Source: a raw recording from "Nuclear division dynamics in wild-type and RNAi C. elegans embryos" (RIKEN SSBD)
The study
A collection of 3D time-lapse DIC recordings of early C. elegans embryos, either wild type (N2) or with one gene silenced by RNAi, made to measure nuclear division dynamics.

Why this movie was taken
It is one recording of many, and was not chosen for what it shows, so it may be uneventful. It shows one embryo after RNAi of tufm-1 (Y66A7A.8; by general gene annotation, not the record, a mitochondrial translation elongation factor). The collection has another tufm-1 recording and wild-type recordings for comparison. Imaging is label-free DIC: no fluorescent marker, and grey levels reflect optical relief, not the amount of any molecule. The six panels are six focal planes of the same embryo, 3.5 µm apart, in reading order, so a nucleus can pass from one panel to the next. Scale 0.158 µm per pixel as given; frames were later shrunk, so this may not hold for displayed pixels. 180 frames, 40 s apart, 0 to 119.3 min; time since fertilisation is not recorded. Anterior is not marked. Each frame was divided by its median brightness, so overall brightness changes are not meaningful. 16 frames are missing and black. RNAi efficiency is not stated.

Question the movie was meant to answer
When and where do nuclei divide in an early embryo after tufm-1 RNAi, and do timing or arrangement differ from wild type?

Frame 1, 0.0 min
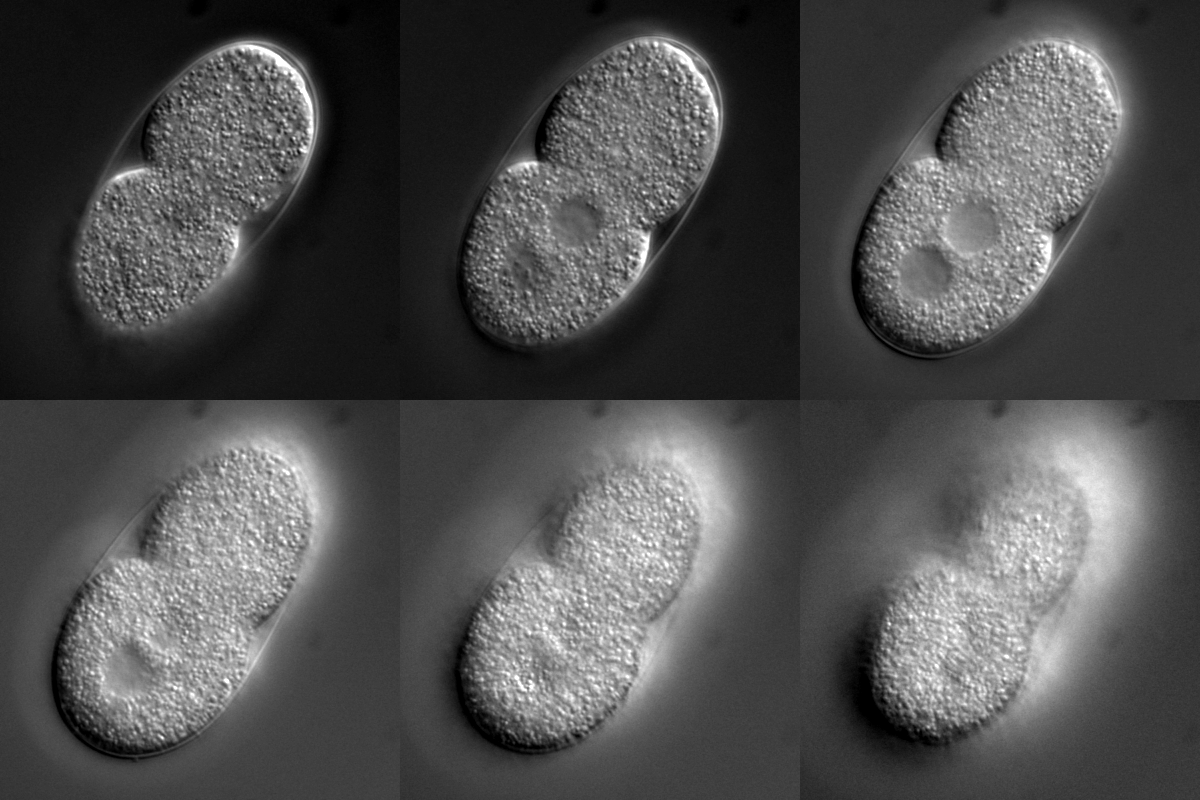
This is a one-cell *C. elegans* embryo, a fertilised egg packed with yolk granules inside a stiff eggshell. Sperm and egg each contribute a pronucleus, and DIC shows these as smooth discs because they exclude the granules. Normally, the sperm centrosomes help set the anterior-posterior axis: cortical actomyosin contracts toward the anterior, PAR proteins separate, and microtubules and dynein bring the pronuclei together. The joined pronuclei then centre and rotate, and an off-centre spindle produces a larger AB and a smaller P1, which divide on different schedules. Losing TUFM-1 should impair translation of mitochondrially encoded respiratory subunits, so the recording tests whether a probable energy deficit alters the timing or placement of divisions, though maternal mitochondria could buffer it.

The embryo is now in late pronuclear migration. Two pronuclei lie close together in one half, at slightly different depths, and do not yet look joined. Because they normally meet posteriorly, that half is probably posterior, with the maternal pronucleus being the one nearer the middle. The deep waist is most likely the pseudocleavage furrow, a transient actomyosin constriction: no membrane separates the halves, and the other half contains no visible nucleus, which argues against a two-cell embryo. Polarisation and contractility therefore appear to be working, but one frame cannot reveal a delay.

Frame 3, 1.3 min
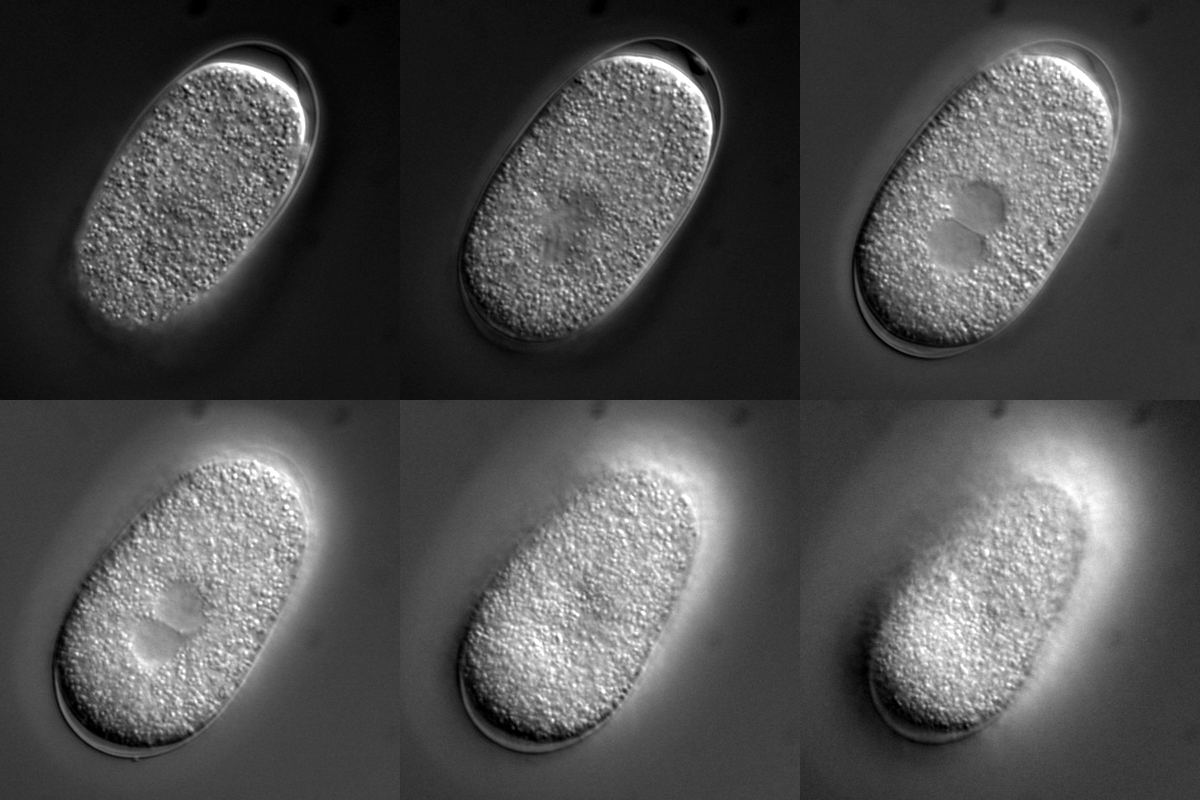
The pronuclei have met and begun moving together toward the cell centre, while the pseudocleavage furrow has relaxed. By 0.7 min the nuclei press against each other along a flat interface and the waist is gone. By 1.3 min the pair has advanced several micrometres from the probable posterior half, without its join visibly rotating. The furrow's disappearance without leaving two cells confirms that it was pseudocleavage, and fits release of cortical actomyosin tension.

Meeting and centration normally depend on dynein pulling along the sperm asters' microtubules. Here the nuclei first converge and then travel as a unit, as that system predicts, though DIC does not show the motors. Centrosomes normally flank the junction, so a turn would still be needed to align the spindle with the long axis. The two nuclear outlines persist, so no mitotic breakdown is evident. Any energy deficit has not blocked these movements; judging their speed requires wild-type comparison.

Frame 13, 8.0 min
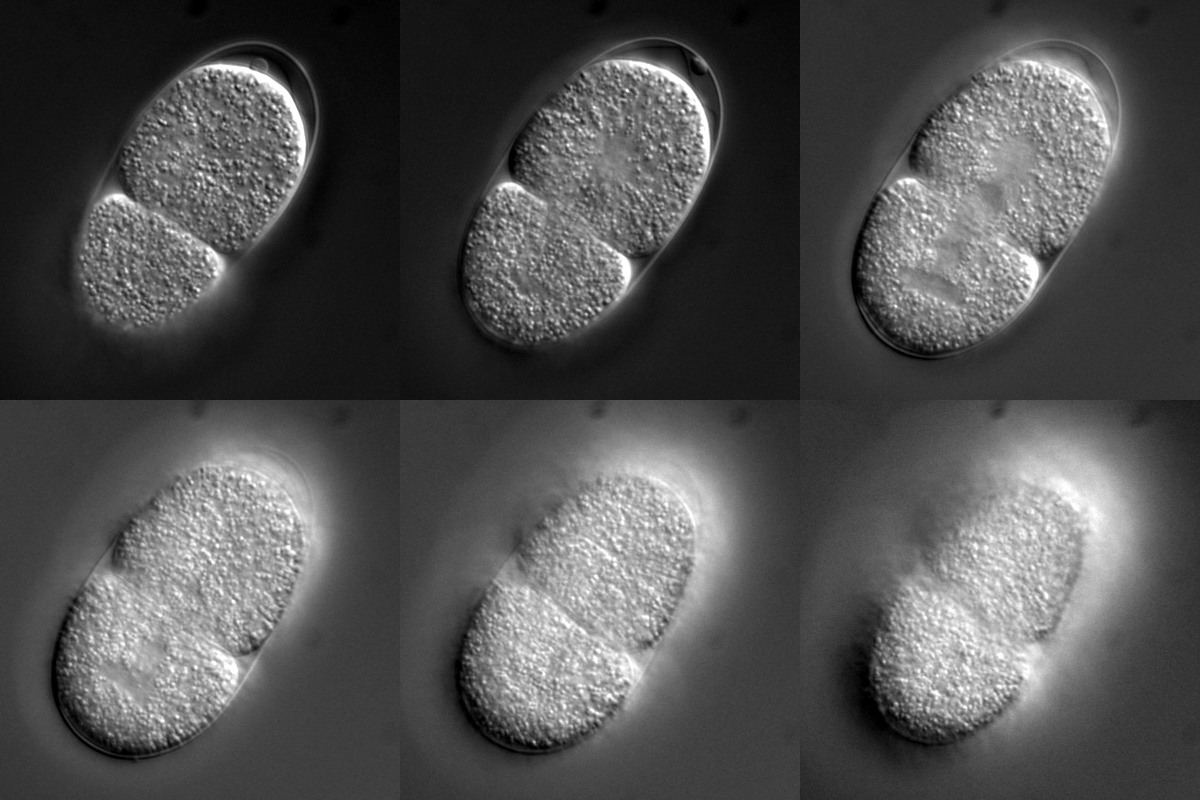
The zygote has completed its first mitosis and is pinching unequally into AB and P1. The pronuclear pair turns as it reaches the centre: the line through the two nuclei, still along the embryo's length at 1.3 min, has swung away by 2.0 min and tips through depth by 2.7–3.3 min, leaving one nucleus largely above the other. The join between them, where the centrosomes normally sit, should then lie along the long axis. The nuclear outlines fade between 3.3 and 4.7 min, marking envelope breakdown, and by 5.3–6.0 min a granule-poor spindle region stretches along that axis, as the turn predicts.

Furrows cut in from opposite sides by 6.7 min. By 8.0 min a boundary crosses the upper planes, but the middle planes still show a central cytoplasmic bridge where the spindle midzone should lie. Normally, midzone and astral signals activate RhoA there, driving an actomyosin ring.

The smaller cell is on the side where the pronuclei met, supporting that end as posterior. Its flattened clear zone probably contains the broadened centrosome typical of P1, produced by strong posterior cortical pulling. Polarity, centration, rotation and spindle displacement therefore work after this RNAi; the roughly 2–3.5 min from breakdown to furrowing shows no obvious stall.

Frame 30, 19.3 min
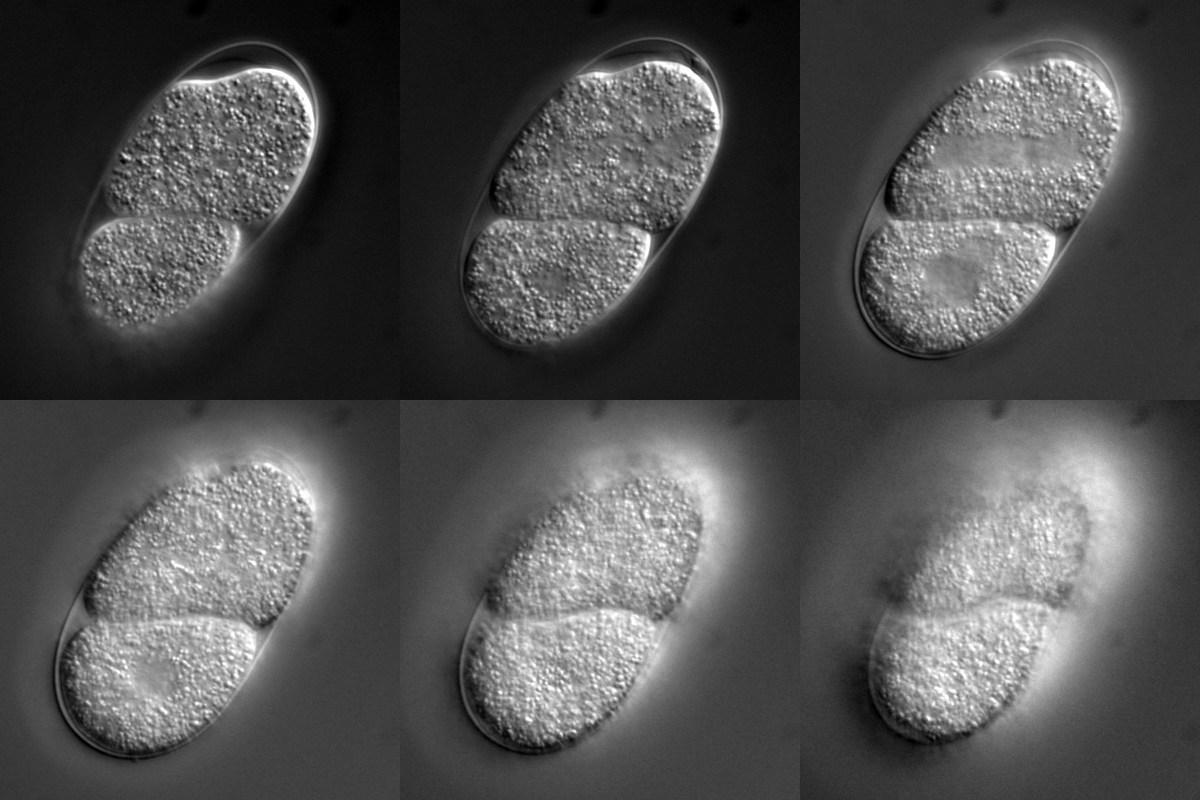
AB has run through interphase and entered anaphase ahead of P1. Cytokinesis finishes first: the bridge is gone by about 10–12 min, and round nuclei re-form in both cells and swell until about 15.3 min, as they normally do through nuclear import and DNA replication. AB's nuclear outline fades around 17.3 min, and by 19.3 min a granule-poor band spans AB, consistent with an elongated anaphase spindle, while a dent on its anterior surface probably marks the starting furrow.

P1's nucleus moves toward the cell centre by 17.3 min, as expected for centration, and only loses its sharp edge at 19.3 min. In wild type, PAR-dependent enrichment of PLK-1 and CDC-25 in AB, plus a stronger replication checkpoint in P1, produces this lag.

AB's spindle lies oblique to the long axis, and the AB–P1 boundary has tilted, probably as elongating AB presses against the eggshell. Asynchrony therefore survives this RNAi; cycle length still needs wild-type comparison.

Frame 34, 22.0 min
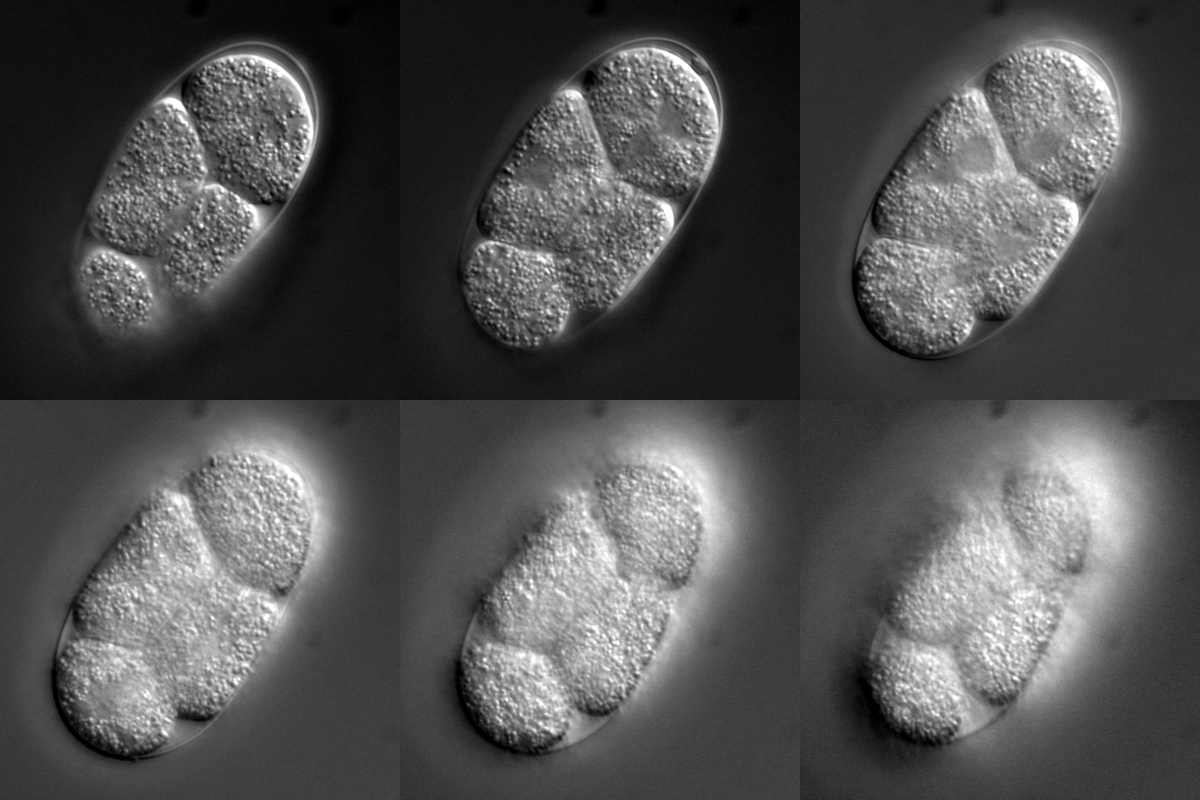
AB and P1 both divide over this interval, leaving the embryo with ABa, ABp, EMS and P2 in the usual diamond. AB's furrow cuts in almost entirely from its anterior surface and separates the daughters in most planes by 20.7 min, as an asymmetric actomyosin ring would. P1 elongates along the embryo's long axis by 21.3 min and is cleaving by 22.0 min, about 2 min behind AB. P2, the smaller cell, takes the posterior pole, but its middle planes still lack a complete boundary with EMS, so cytokinesis may be unfinished.

AB's oblique spindle, confined by the eggshell, probably pushed ABp back along one side and helped tilt P1's division. ABp's side is therefore dorsal and EMS's ventral. P2 now touches ABp but not ABa, the contact that in wild type lets P2's APX-1 activate GLP-1/Notch in ABp alone.

Granule-poor patches in ABa and ABp are probably nuclei re-forming or centrosomal regions. Any energy deficit has blocked neither cleavage.

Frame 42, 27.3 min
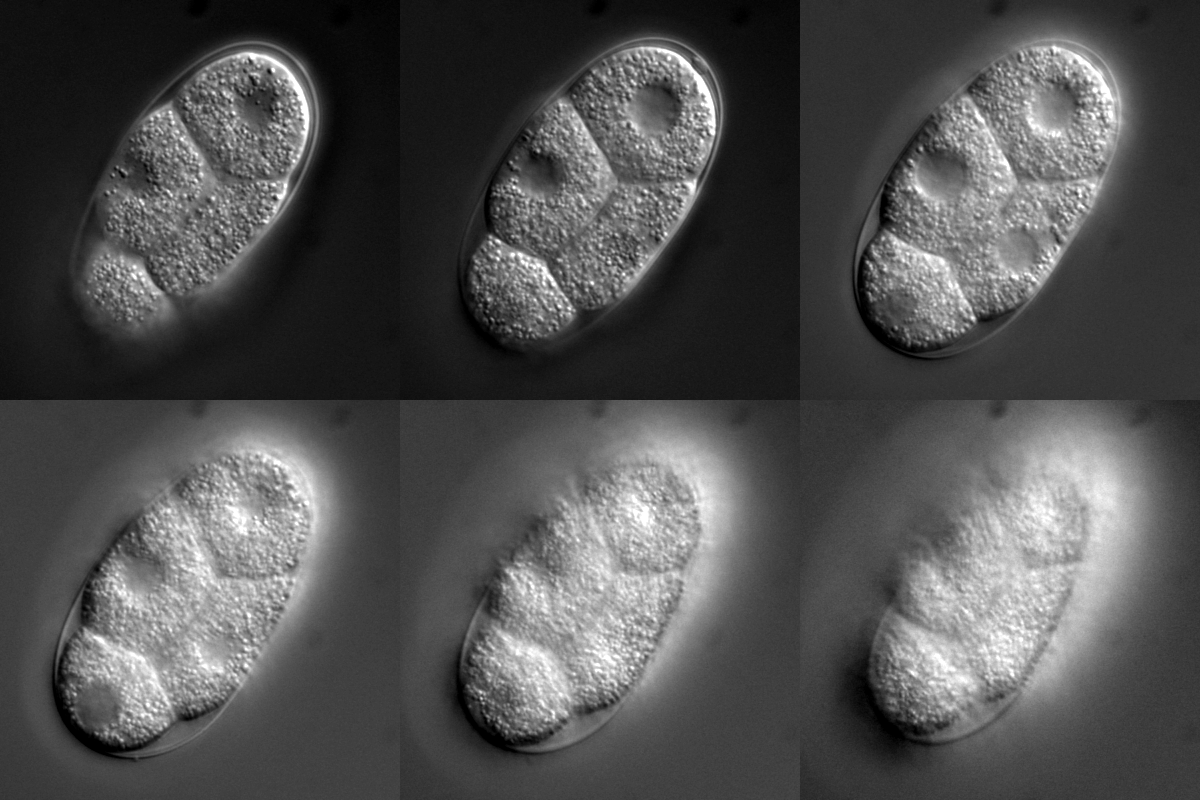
All four cells have entered interphase: nuclear envelopes have re-formed, and the nuclei are swelling, normally through import and DNA replication. ABa and ABp lead, with clear discs by 24.0 min that are large and sharply bounded by 27.3 min. EMS and P2 show smaller nuclei, also from about 24 min, consistent with their later exit from mitosis. The AB–P1 lag has therefore passed to the daughters, and no nucleus has yet broken down.

The ABa and ABp nuclei move away from their shared boundary toward their cell centres, probably drawn by dynein acting on centrosomal microtubules.

P1 cytokinesis now looks complete, with P2 bounded in the middle planes by 24.0 min. As mitotic rounding relaxes, ABa and EMS flatten into a broad straight contact, and by 27.3 min P2 becomes angular against ABp and EMS. Falling cortical tension plus cadherin adhesion would explain this. P2 still touches ABp and EMS but not ABa, preserving the contacts through which it normally signals to both neighbours.

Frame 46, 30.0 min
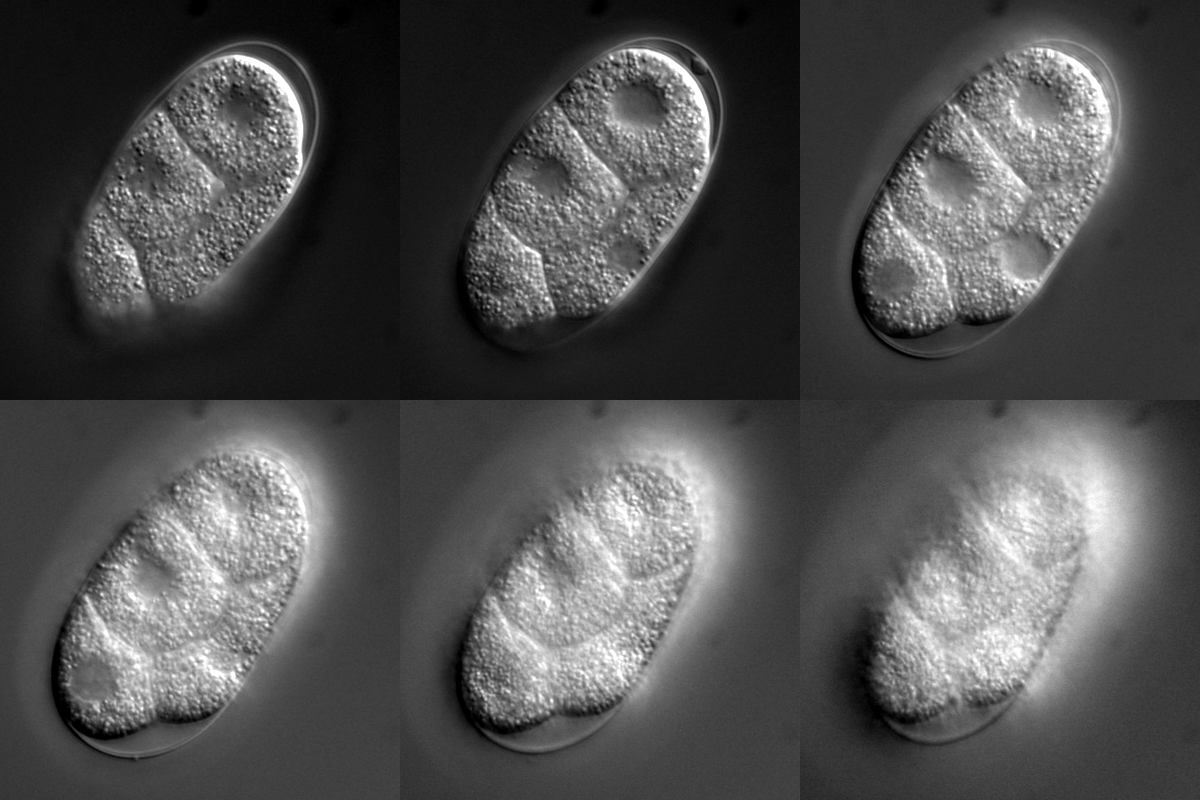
The four-cell embryo is changing its packing while all four nuclei remain in interphase or early prophase. P2 slides dorsally along ABp as EMS takes up more of the posterior end, so by 30.0 min they lie almost side by side, with a notch between them at the pole. The dorsal gap beside ABp and P2 closes, whereas fluid spaces open at both poles. Adhesion, cortical tension and shell confinement probably drive this together, although some of the apparent shift could be the embryo rolling inside its shell. P2 still borders ABp and EMS but not ABa, preserving its signalling contacts.

The ABa and ABp nuclei remain large. ABp's edge looks less crisp by 30.0 min and ABa's disc slightly flattened, perhaps an approach to mitosis, but a change of focal depth could also explain this. The EMS and P2 nuclei become clearer and stay bounded, consistent with their lag. No breakdown or furrow is certain yet, so the synchrony of the AB daughters cannot be judged.

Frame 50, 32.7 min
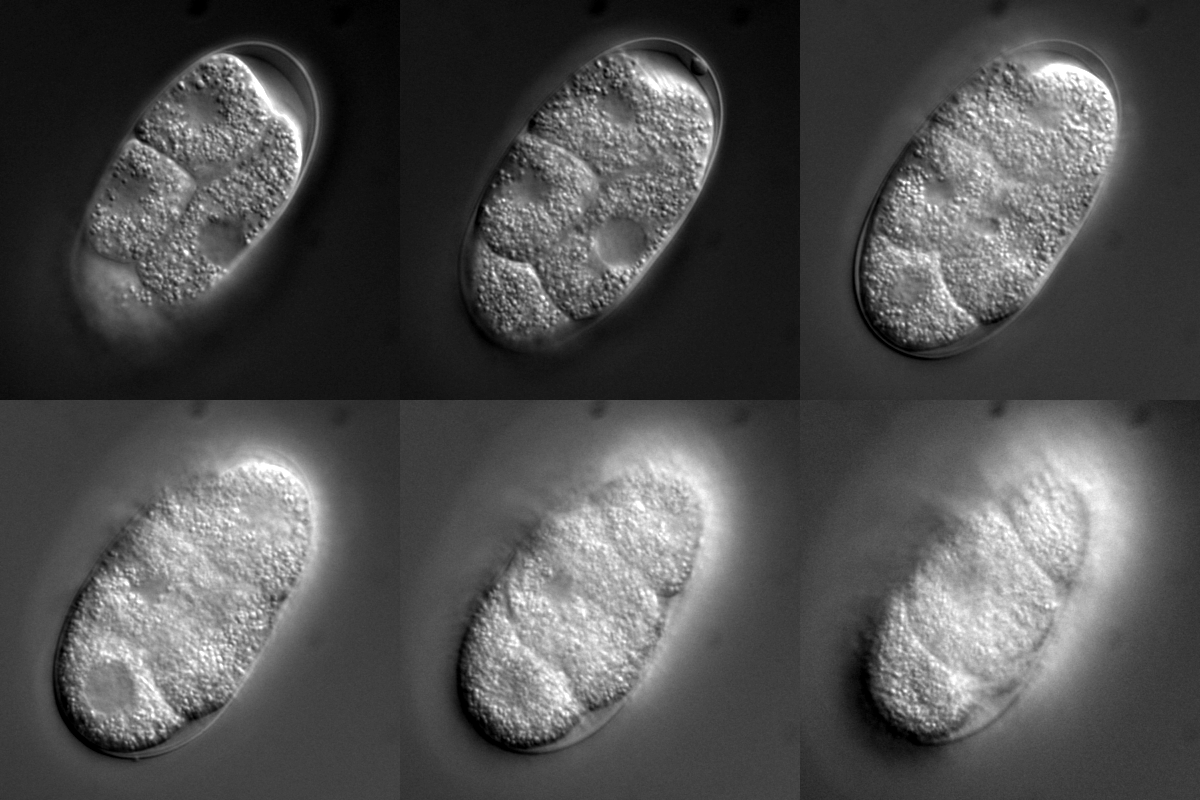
ABa and ABp have entered mitosis almost together and, by 32.7 min, are probably in anaphase, with ABa already furrowing. Their large nuclei shrink to small, blurred clear areas at 30.7–31.3 min, so envelope breakdown was probably near 30–31 min, supporting the earlier hint of approaching mitosis. By 32.7 min, granule-poor patches lie at different depths within both cells, consistent with separated spindle poles or chromosome sets. An indentation at ABa's anterior surface fits a contractile actomyosin furrow. These spindles run partly through the focal planes, as expected for AB daughters dividing across the left-right axis, but completed separation cannot be confirmed.

EMS and P2 keep round, bounded nuclei, so they still lag and the AB daughters' near-synchrony now shows. EMS's nucleus moves into upper planes while P2's moves deeper, and the posterior notch narrows. Elongating AB daughters probably push their neighbours inside the shell, perhaps with some whole-embryo rolling. The RNAi has not prevented this mitotic entry.

